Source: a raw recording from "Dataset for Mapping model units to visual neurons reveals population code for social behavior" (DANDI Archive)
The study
The authors ask how the types of lobula columnar (LC) neuron, which carry visual signals from the fruit fly's optic lobe to its central brain, together encode the sight of a female and guide male courtship. They combine silencing of LC types, a neural network model and calcium imaging.

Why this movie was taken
It is one of many recordings collected to measure visual responses of five LC types (LC6, LC11, LC12, LC15, LC17); the file does not name its type. A head-fixed male Drosophila, 4-7 days old, on an air-supported ball faced a screen on his right showing moving spots and an animated female; stimulus times are not recorded. The target is an optic glomerulus (massed LC axon terminals), right hemisphere. Single-plane two-photon imaging of GCaMP6f, brighter when calcium rises. Left: fluorescence. Right: smoothed rise above each pixel's 25th percentile in this clip, black to white. Excerpt near the session's start: 200 frames, 15 raw frames averaged in each, about 0.3 s apart, 0-59.7 s. Sideways motion corrected; depth motion can alter shape and brightness. Speckle is photon noise. Contrast fixed; scale unknown; view may be rotated or mirrored.

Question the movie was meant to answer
Does calcium in the LC axon terminals change during the visual session, and if so when and where?

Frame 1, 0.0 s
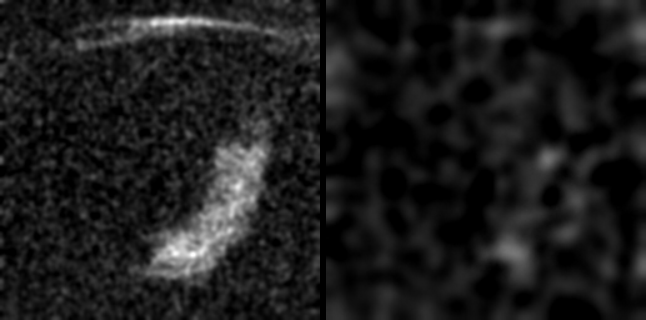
The curved band is an optic glomerulus, where the axons of one LC type converge and release transmitter onto central-brain neurons. Each LC cell spreads its dendrites over a small patch of the lobula and so samples one part of visual space. In most LC types studied elsewhere, the axons largely lose that map as they intermingle in the glomerulus, so the summed signal says more about which feature appeared than where. When a preferred feature excites the dendrites, depolarization reaches the terminals, voltage-gated calcium channels open, and calcium both drives release and brightens GCaMP6f. The experiment asks whether moving spots or an animated female engage these terminals; single boutons are not resolved here.

At the start, the terminals appear close to rest. GCaMP6f outlines the whole glomerulus, but this brightness mixes indicator amount with resting calcium, so the brighter end need not be more active. The rise map shows only faint patches, mainly at that end and near the opposite one, hardly stronger than fluctuations outside the glomerulus. They could be slight spontaneous activity, but photon noise is as likely. The thin arc away from the glomerulus is probably autofluorescent tissue at the brain's surface, a useful control for motion.

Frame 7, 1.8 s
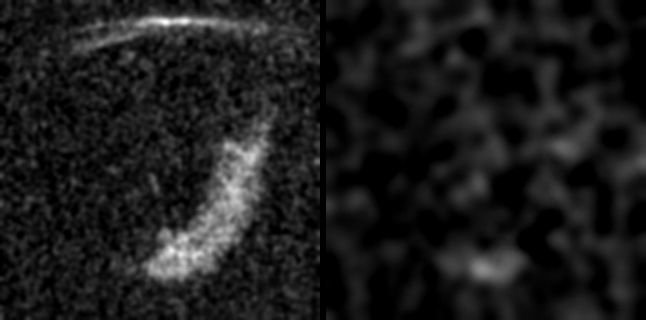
The LC terminals stay near rest through these two seconds, with no calcium rise that spreads along the glomerulus or builds from one moment to the next. The faint rise at the brighter end keeps returning but changes position and shape within a third of a second, without steady growth. Shot noise grows with brightness, so indicator-rich terminals would flicker most even at constant calcium; a little spontaneous activity in a few axons remains possible.

If a preferred stimulus drove many LC cells together, their intermingled terminals should probably brighten over much of the band. GCaMP6f typically takes a few hundred milliseconds to decay, so such a response should persist across neighbouring frames. Its absence suggests that either nothing effective was on the screen or this LC type responded too weakly to detect; without stimulus times, the two cannot be separated. This stretch therefore serves as a provisional baseline.

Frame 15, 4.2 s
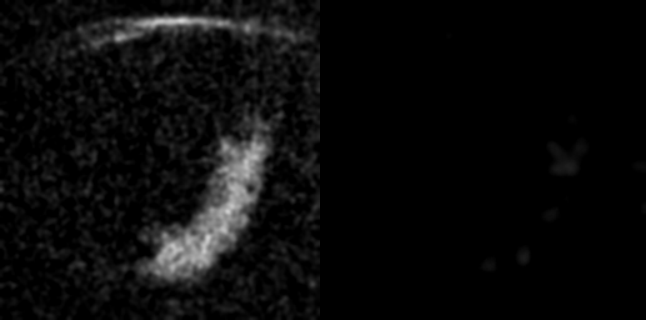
The LC terminals show no convincing calcium change here. Their average signal has settled by about 4% since the first second and a half, so any small activity at the start has waned. At 3.9 s a weak rise runs along the narrower end of the glomerulus and into its middle, following the band more closely than earlier patches did. It is barely stronger than the flicker before it and does not grow, so slight activity in a few axons is possible but unproven.

The near-blank rise map at 4.2 s should not be read as terminals falling silent: the signal-free tissue darkens at the same instant and the terminals dim by about the same amount, so their own signal has hardly moved. Calcium in these axons cannot dim the whole field. Stray light has probably dropped, and since similar falls lasting about one to two seconds occur in recordings from five other flies of this dataset, light leaking from the screen is the likeliest source. The display has then probably changed, perhaps to a darker image, although no stimulus record confirms it. From here, terminals are better judged against their surroundings than against the earlier baseline.

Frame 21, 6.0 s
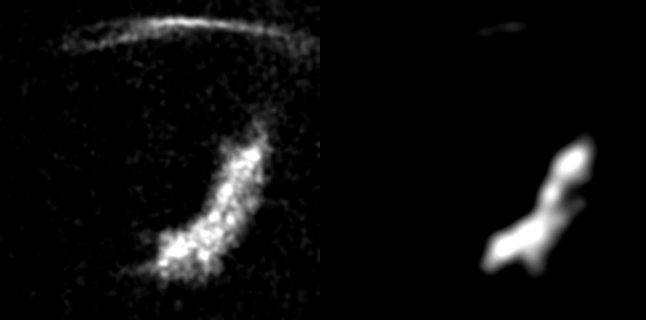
The LC terminals are now clearly active, and their calcium has been climbing for about 1.5 s. The rise begins by 4.5 s, when a continuous strip brightens from the brighter end through the middle to the narrower end. Measured against the falling background, the whole glomerulus stands roughly 15% above rest at 4.5 s, 25% at 4.8 to 5.1 s, 45% at 5.7 s and 55% at 6.0 s; the middle values are approximate because the background drops below the displayed range. That drop also makes the response look as if it fades at 5.1 s, when it does not. Many axons were probably depolarized together, with calcium channels opening faster than pumps could keep up and transmitter release growing. The near-simultaneous spread fits intermingled terminals sharing one input. The surface arc brightens too, by about 20%, but levels off by 4.8 s while the terminals keep climbing, so movement cannot explain the ramp.

A visual cause is now likely. Background falls and terminals rise together, and in recordings from five other flies the terminals also brighten during most such falls. An expanding or approaching dark object would darken the screen gradually and could drive a loom-sensitive type such as LC6; LC11 responds to small moving objects instead (PMC5293491). That identity is a guess. The unevenness may reflect which axons were recruited, but not where the stimulus was.

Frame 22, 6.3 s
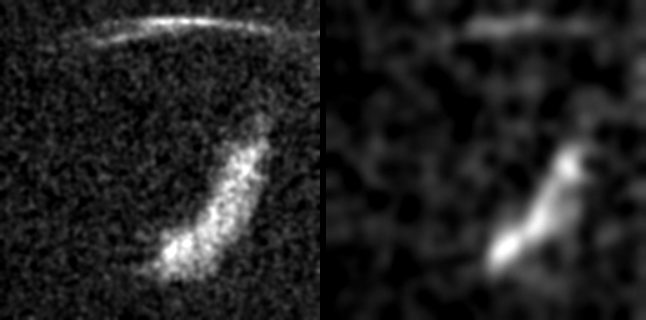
The terminals' calcium response is already subsiding, yet it persists along the glomerulus, which supports a real, brief activation rather than a one-frame artefact. The rise stays strongest at the two ends and in the middle along the concave side, but it has narrowed and weakened, and the branch toward the convex edge near the brighter end has largely faded. Calcium channels probably closed as depolarization waned, while pumps and buffers lowered calcium; a drop this large in 0.3 s is plausible for GCaMP6f after short drive.

The background returns to its earlier level at the same moment, so the true fall is larger than the map shows: against their surroundings, the terminals go from about 55% above rest to about 23%. If the dark background marked a dark object on the screen, that object has probably just vanished, and the response would be ending with its stimulus. Fewer active axons or local inhibition would look the same. The surface arc, once the background is allowed for, is as bright as at 6.0 s, so a depth shift probably contributes little to the loss.

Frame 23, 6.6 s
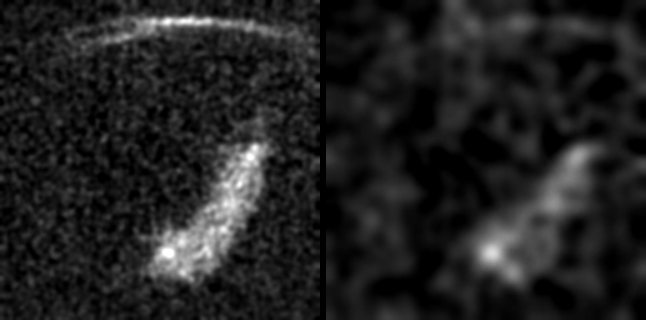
The LC terminals are clearing calcium: the rise has faded along most of the glomerulus within 0.3 s, most clearly through the middle of the concave side and at the narrower end. A weak increase of about 12% still follows the band, so calcium has not fully returned to its earlier level. Climbing from 4.5 s, peaking at 6.0 s and largely decaying by 6.6 s, the event is asymmetric: a slow build over 1.5 s and a fall several times faster. That fits a shared depolarization that grew and then stopped abruptly, followed by pumping and buffering, with GCaMP6f's own decay stretching the tail.

The exception is a compact spot at the brighter end, bright in the fluorescence itself. A few axons or boutons there may still be active, or may have taken in more calcium and be clearing it later. It sits slightly away from the 6.3 s maximum, however, so photon noise or a new depth is also possible. The surface arc's rise weakened too, so motion may contribute to the fall, though the terminals' loss is larger.

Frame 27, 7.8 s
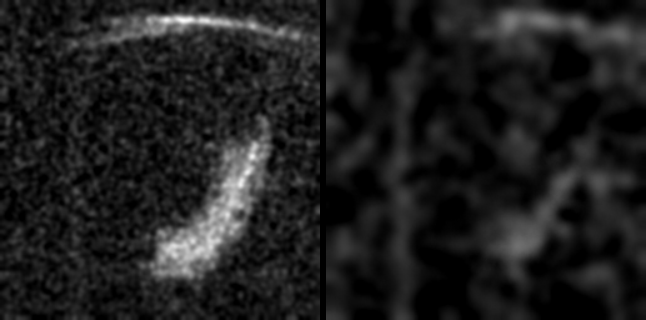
The LC terminals fire up a second, local calcium rise at the brighter end while the shared response stays weak. The compact spot seen at 6.6 s persists, stretches along the concave edge at 6.9 s, peaks sharply at 7.2 s and has fallen by 7.5 s, so photon noise is now an unlikely explanation. The regrowth at 7.2 s points to renewed calcium entry rather than slow clearance, probably in a few axons or boutons driven harder than their neighbours. A weaker rise along the concave side to the narrower end suggests that other terminals were engaged too.

By 7.8 s the spot is gone and only a faint rise remains along the band. Decay probably contributes, but the glomerulus also changes outline: the fine processes beside the spot vanish, the brighter end becomes blunter and the narrower end reaches farther. The surface arc's rise shifts as well, so a depth movement probably carried the active terminals partly out of plane. An earlier, smaller shift could also have sharpened the spot, leaving its true size and end time uncertain.

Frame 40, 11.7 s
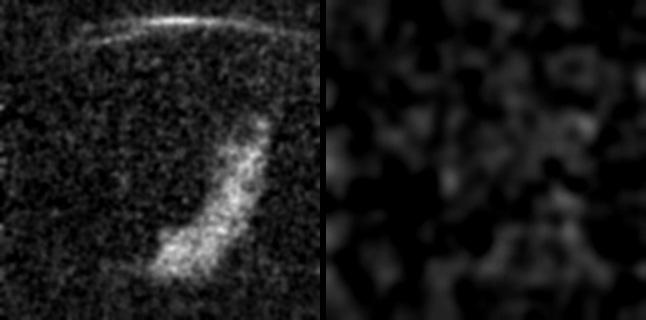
The LC terminals return to near rest and stay there, so the activity of 4.5 to 7.5 s was a short episode rather than the start of sustained drive. By 8.1 s the glomerulus as a whole is within a few percent of its level before the response. Weak rises at 8.1 to 9.0 s lie in the middle and where it meets the brighter end, while the narrower end is dimmer and the surface arc is at its brightest, so a change of depth explains them at least as well as lingering calcium. From 9.6 s only small patches remain, changing place from moment to moment and hardly stronger than the flicker outside the glomerulus. Channels have probably stayed mostly closed while pumps cleared the remaining calcium, leaving little evoked transmitter release.

The surface arc's rise fades after 9.0 s, suggesting that the tissue settled back toward its usual depth. The terminals do not brighten again when it does, so the depth shift I invoked at 7.8 s may have hastened the apparent fall but did not hide a continuing large response. The background stays at its usual level, with no second dark episode. An ineffective stimulus, a pause between stimuli or adaptation could each explain the quiet.

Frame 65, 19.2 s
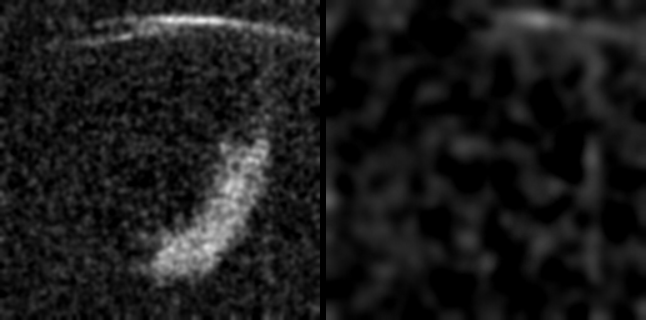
The LC terminals remain close to rest, with no shared calcium rise like that at 6.0 s in any frame of this interval, so even a response as brief as the earlier one did not occur. Weak patches recur within the glomerulus at the brighter end (12.9, 15.6 and 18.0 s) and near the narrower end (14.4, 16.8 and 18.0 s), but they shift position and never join up, and the average over the whole band stays within its ordinary scatter. A few axons may be releasing a little transmitter spontaneously, yet shot noise in indicator-rich terminals predicts the same pattern. The background also stays steady, so nothing suggests another dark stimulus like the one suspected earlier.

By 19.2 s the glomerulus has lost the thin tip at its narrower end and the bump beside its brighter end, while the surface arc brightens. That pairing suggests tissue movement in depth, perhaps from the fly's own motion, rather than changing calcium. The faint straight streak near the convex edge runs beyond the terminals, so it is probably not axonal activity either.

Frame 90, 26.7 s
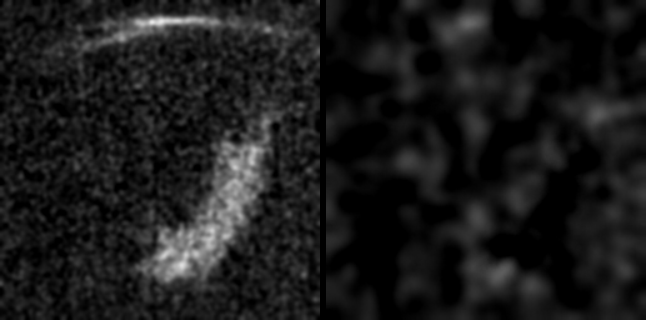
The LC terminals stay near rest, and no frame here resembles the shared rise at 6.0 s. From 20.1 to 21.6 s a weak increase of 5 to 8% lies within the middle of the glomerulus, but it comes with the surface arc at its brightest and the narrower end at its dimmest, and it is gone by 21.9 s as the arc settles. A few axons may have let in a little calcium, yet terminals carried through the focal plane would give the same opposite changes in the two parts, with almost no change in the total. At 26.7 s only small separate patches remain, including one at the brighter end.

The narrower end illustrates the same thing in reverse. As the arc's rise fades after 21 s, the glomerulus regains its thin tip, and weak rises appear around that tip from 24.3 to 26.7 s, so terminals returning to the focal plane explain them at least as well as calcium entry does. This recovery supports the reading at 19.2 s that the tip was lost through depth movement. Transmitter release probably stays at its resting level throughout.

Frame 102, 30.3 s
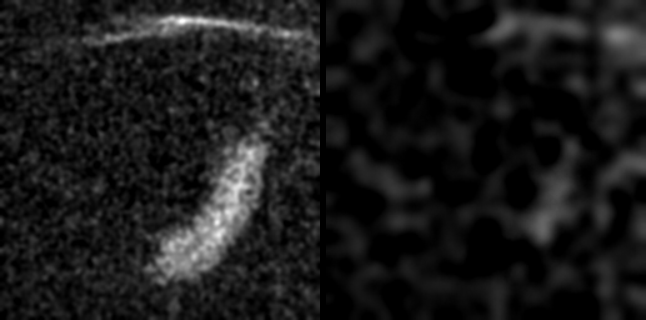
The LC terminals stay near rest until the end of this interval, when a weak rise appears along the middle of the glomerulus at 30.3 s. Until 29.1 s only faint patches come and go, so most terminals probably admit little extra calcium. A small rise near the middle at 29.7 s may be the first sign of the later one, which is more continuous but still far weaker than the shared response at 6.0 s and leaves both ends largely unaffected.

A few axons could be starting to respond, but movement explains the change at least as well. The surface arc's rise builds from 29.1 to 30.3 s, while the glomerulus loses the bump beside its brighter end and its thin tip dims, much as at 19.2 s. A tissue shift could bring more indicator-rich terminals into the plane at the middle without any calcium entry. Growth while the arc holds steady would favour real activity.

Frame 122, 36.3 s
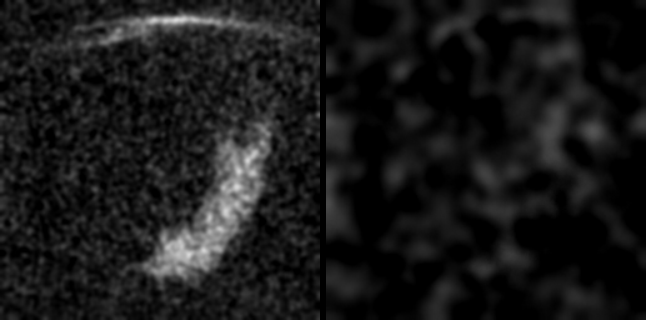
The LC terminals give no shared response here. At most, a few axons admit a little calcium. The rise at 30.3 s does not grow along the band: by 31.2 s it shrinks to a faint patch where the middle meets the brighter end, while the surface arc's rise strengthens, so the test I set for real activity fails and movement remains the simpler account.

At 32.1 s a patch lies in the middle with the arc still bright, and at 32.4 s three small spots stand out beside it as the arc fades. Because the patch came first, with the tissue still displaced, the spots are probably its remnant rather than fresh calcium entry, though a brief local event is possible; they are faint by 33.3 s. A weak rise at 35.4 s lifts the whole band by about 5%, mostly from the middle toward the narrower end, with the arc quiet. It lasts one frame, and some of it falls outside the band. The narrower end then gains signal at 36.0 s as the thin tip returns, so the focal plane is probably still shifting. Transmitter release from most terminals is likely low.

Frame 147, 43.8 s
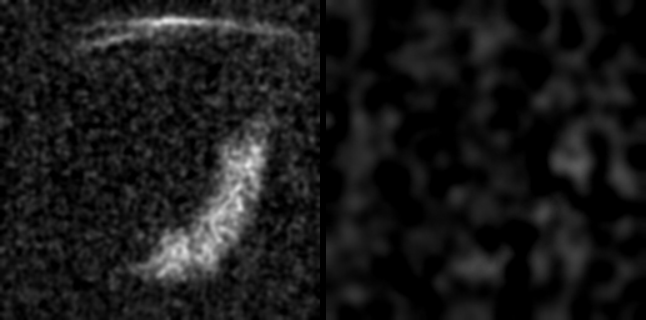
The LC terminals still give no shared response, but a group at the brighter end briefly admits calcium at 37.2 s. That end brightens by about 13% within 0.3 s, with a compact patch bright in the rise map, then drops to 3% at 37.5 s, when a weaker remnant extends along the concave edge, and is back at its usual level by 37.8 s. The surface arc is quiet throughout and the rest of the band hardly changes, so movement is a less obvious cause than at 30.3 s. It recalls the local event at 7.2 s at under half the size. Brief depolarization of a few axons, cleared by pumps and buffers within about half a second, would fit; the background shows no dark episode, so a spontaneous event or a weak stimulus is possible. One strong frame and one weak one leave noise unlikely but not excluded.

The weak rises from 40.2 to 42.0 s, where the brighter end meets the middle, come with a stronger arc and a smoother outline to the brighter end, so a depth shift probably contributes. By 43.8 s the arc is quiet and a faint patch lies near the narrower end. A few axons may be active there, but the brighter end's pointed tip has also returned, so the focal plane is probably still moving. Most terminals remain near rest.

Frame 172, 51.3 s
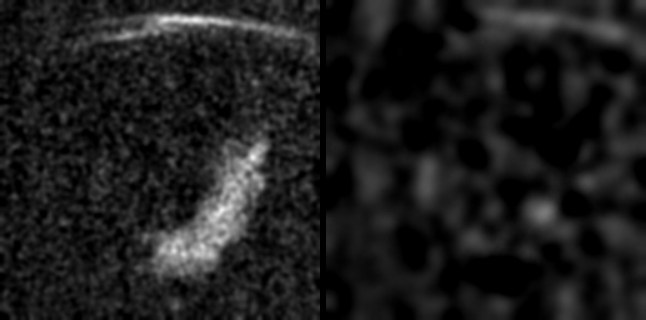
The LC terminals stay near rest, with weak, shifting rises in the middle of the glomerulus from about 49.5 s but no shared activation. A patch lies higher in the middle at 49.5 s, a compact one is clear lower in the middle at 50.1 s, it is nearly lost at 50.4 to 50.7 s, two spots appear toward the brighter end at 51.0 s, and a compact spot is back near the 50.1 s site at 51.3 s. This is recurrence rather than persistence, so it gives no evidence of sustained input to one group of axons. A few could be admitting calcium briefly and repeatedly, but photon noise on indicator-rich terminals adds to such a pattern.

A depth shift explains the setting better. The surface arc's rise appears by 48.9 s, before the patches are clear, and lasts with them, while the brighter end loses its bump and the narrower end dims by up to a fifth. The middle averages a few percent up and the whole band does not rise. The same combination accompanied the middle rise at 30.3 s, suggesting that movement repeatedly brings indicator-rich terminals into the plane. If the rises fade as the arc settles, movement would be favoured.

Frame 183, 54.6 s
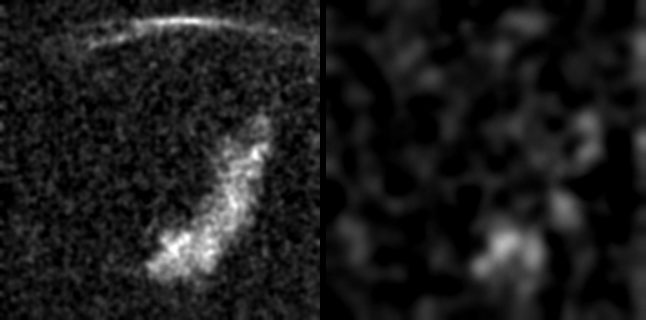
The LC terminals begin a second multi-site calcium rise, the clearest since the first episode. From a faint increase at the brighter end at 54.0 s, the whole band gains about 7% by 54.3 s and 12% by 54.6 s, with the brighter end 18% up. That end shows two adjoining patches that stand out in the fluorescence too, with weaker patches toward the middle and near the narrower end. Several groups of axons were probably depolarized within about 0.6 s. The distribution recalls 6.0 s but is patchier and about a fifth as strong, so recruitment may be smaller or just starting. The background keeps its usual level, so the darkening that accompanied the first response is absent; a different stimulus or internal drive would be needed.

Movement may contribute, because the bump beside the brighter end and the thin tip have returned. The bump was already back at 54.0 s without a comparable rise, however, and the surface arc is near its quiet level, which favours calcium entry.

The earlier weak rises in the middle fade by 53.4 s as the arc's rise fades. By the test I set, that favours movement over local drive.

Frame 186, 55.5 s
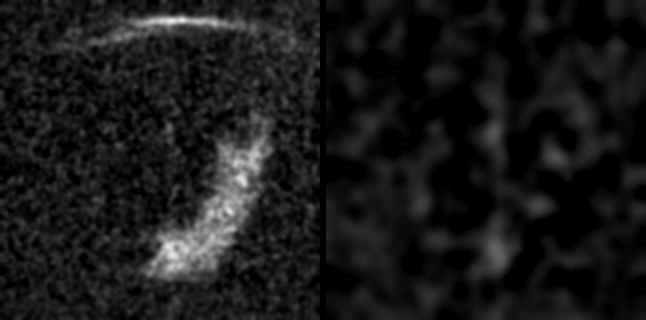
The LC terminals do not build the 54.6 s rise into a shared response; they lose most of it within 0.3 s, so my suggestion that recruitment was just starting was wrong. By 54.9 s the adjoining patches at the brighter end have shrunk to one narrow remnant, and the patch toward the middle is gone. A weak remnant stays near the same site at 55.2 and 55.5 s. This fits brief calcium entry into some axons, probably followed by pumping and buffering while GCaMP6f decays, although indicator-rich terminals there flicker most anyway.

The narrower end brightens as a strip at 54.9 s, but its thin tip also reaches farther and then shortens as the strip fades. Terminals moving through the focal plane explain that better than a second wave of activity. Movement may also have hastened the loss at the brighter end, whose outline changes too. Compared with 6.0 s, this event is smaller and patchier, and its calcium origin is less certain.

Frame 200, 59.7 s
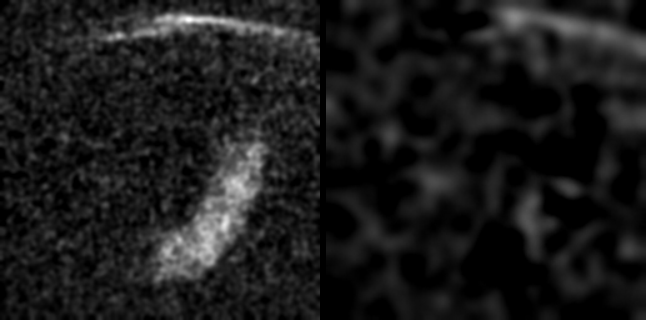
The LC terminals stay near rest to the end of the clip, with no shared calcium rise. After the 54.6 s event they do not fire up again: weak patches at the brighter end at 56.1 and 57.0 s and one near the convex edge at 57.0 s fade by 57.6 s, and by 58.2 s the band is almost blank. Most terminals are probably releasing little transmitter.

A faint rise then appears in the middle at 59.1 s, sharpens at 59.4 s close to the site that was bright at 50.1 s, and is still there at 59.7 s. Meanwhile the surface arc is strong, the thin tip at the narrower end is lost and the whole band dims by about 10%. Net loss with a local gain is what a shifting plane would give, and the arc has swelled about every 10 to 12 s since 8.4 s, so recurring depth movement explains it better than calcium entry.

Over this minute, calcium in these axons rises convincingly at 4.5 to 7.5 s, along the whole glomerulus and then locally at the brighter end; 54.6 s is smaller but probable, and 37.2 s a local candidate. The first began as the background darkened, which makes a screen stimulus its likely cause; the others have no such marker, and none can be tied to a particular visual feature.

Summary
LC axons carry visual signals from the lobula to an optic glomerulus. There, depolarization opens calcium channels in the terminals, driving transmitter release and brightening GCaMP6f. The terminals stayed near rest until about 4.2 s, when the background light fell across the whole field. Calcium then climbed along the whole glomerulus from 4.5 s, reaching roughly 25% above rest by 4.8 s and 55% at 6.0 s. It fell to about 23% at 6.3 s as the background returned, and to 12% by 6.6 s. A slow shared build and fast fall fit growing depolarization of many axons that stopped abruptly, followed by pumping and buffering. A compact group at the brighter end rose again, peaking at 7.2 s, probably through renewed calcium entry into a few axons.

From about 8 s the terminals were mostly quiet. The brighter end rose locally by 13% at 37.2 s, and a patchy, multi-site rise lifted the whole band by 12% at 54.6 s and lost most of its strength within 0.3 s. Weak middle rises near 20, 30, 50 and 59.7 s accompanied changes in the surface arc and the glomerulus's outline, with no net gain along the band, so depth movement explains them better than calcium.

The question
The movie answers largely yes. Calcium in the LC terminals changes: the rise from 4.5 to 6.6 s spans the glomerulus, lasts several frames, and keeps climbing after the surface arc has levelled off. The 6.6 to 7.5 s frames add a local rise at the brighter end, although a depth shift blurs its size and end. The 54.6 s event is weaker but probable, and 37.2 s is a local candidate. No other shared response occurred in any frame.

The first response is probably visual. It developed while background light fell for about 2 s, and similar falls occur in recordings from five other flies, whose terminals usually brighten during them. Light leaking from a screen that darkened would explain this. Without stimulus times or LC type, the movie cannot show which stimulus it was, or whether the later events were visual or spontaneous.

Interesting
1. The response grew for 1.5 s as the background darkened gradually, then fell as it recovered. An expanding dark object or an approaching female could do this, and a loom-sensitive type such as LC6 would suit it better than LC11, which responds to small moving objects (PMC5293491). I am fairly confident of a display change, much less of the object. Stimulus logs, or looming, dimming and small-spot trials compared, would settle it.

2. Terminals at the brighter end regrew calcium at 7.2 s after the shared rise faded, and the same end led at 37.2 and 54.6 s. Some axons there may receive later or extra drive, or local inhibition may differ. I am moderately sure of the rises, less of their cause. Volumetric imaging with a calcium-insensitive red marker, repeated over identical stimuli, would test it.

3. The tissue shifts rhythmically: the surface arc swells about every 10 to 12 s (near 8, 20, 31, 41 and 51 s, and again at the end), while the middle of the glomerulus brightens and its narrower end dims. I am fairly sure of movement, but can only guess that the fly's own muscles or internal pumping cause it. Simultaneous video of the legs, proboscis and abdomen would test that.

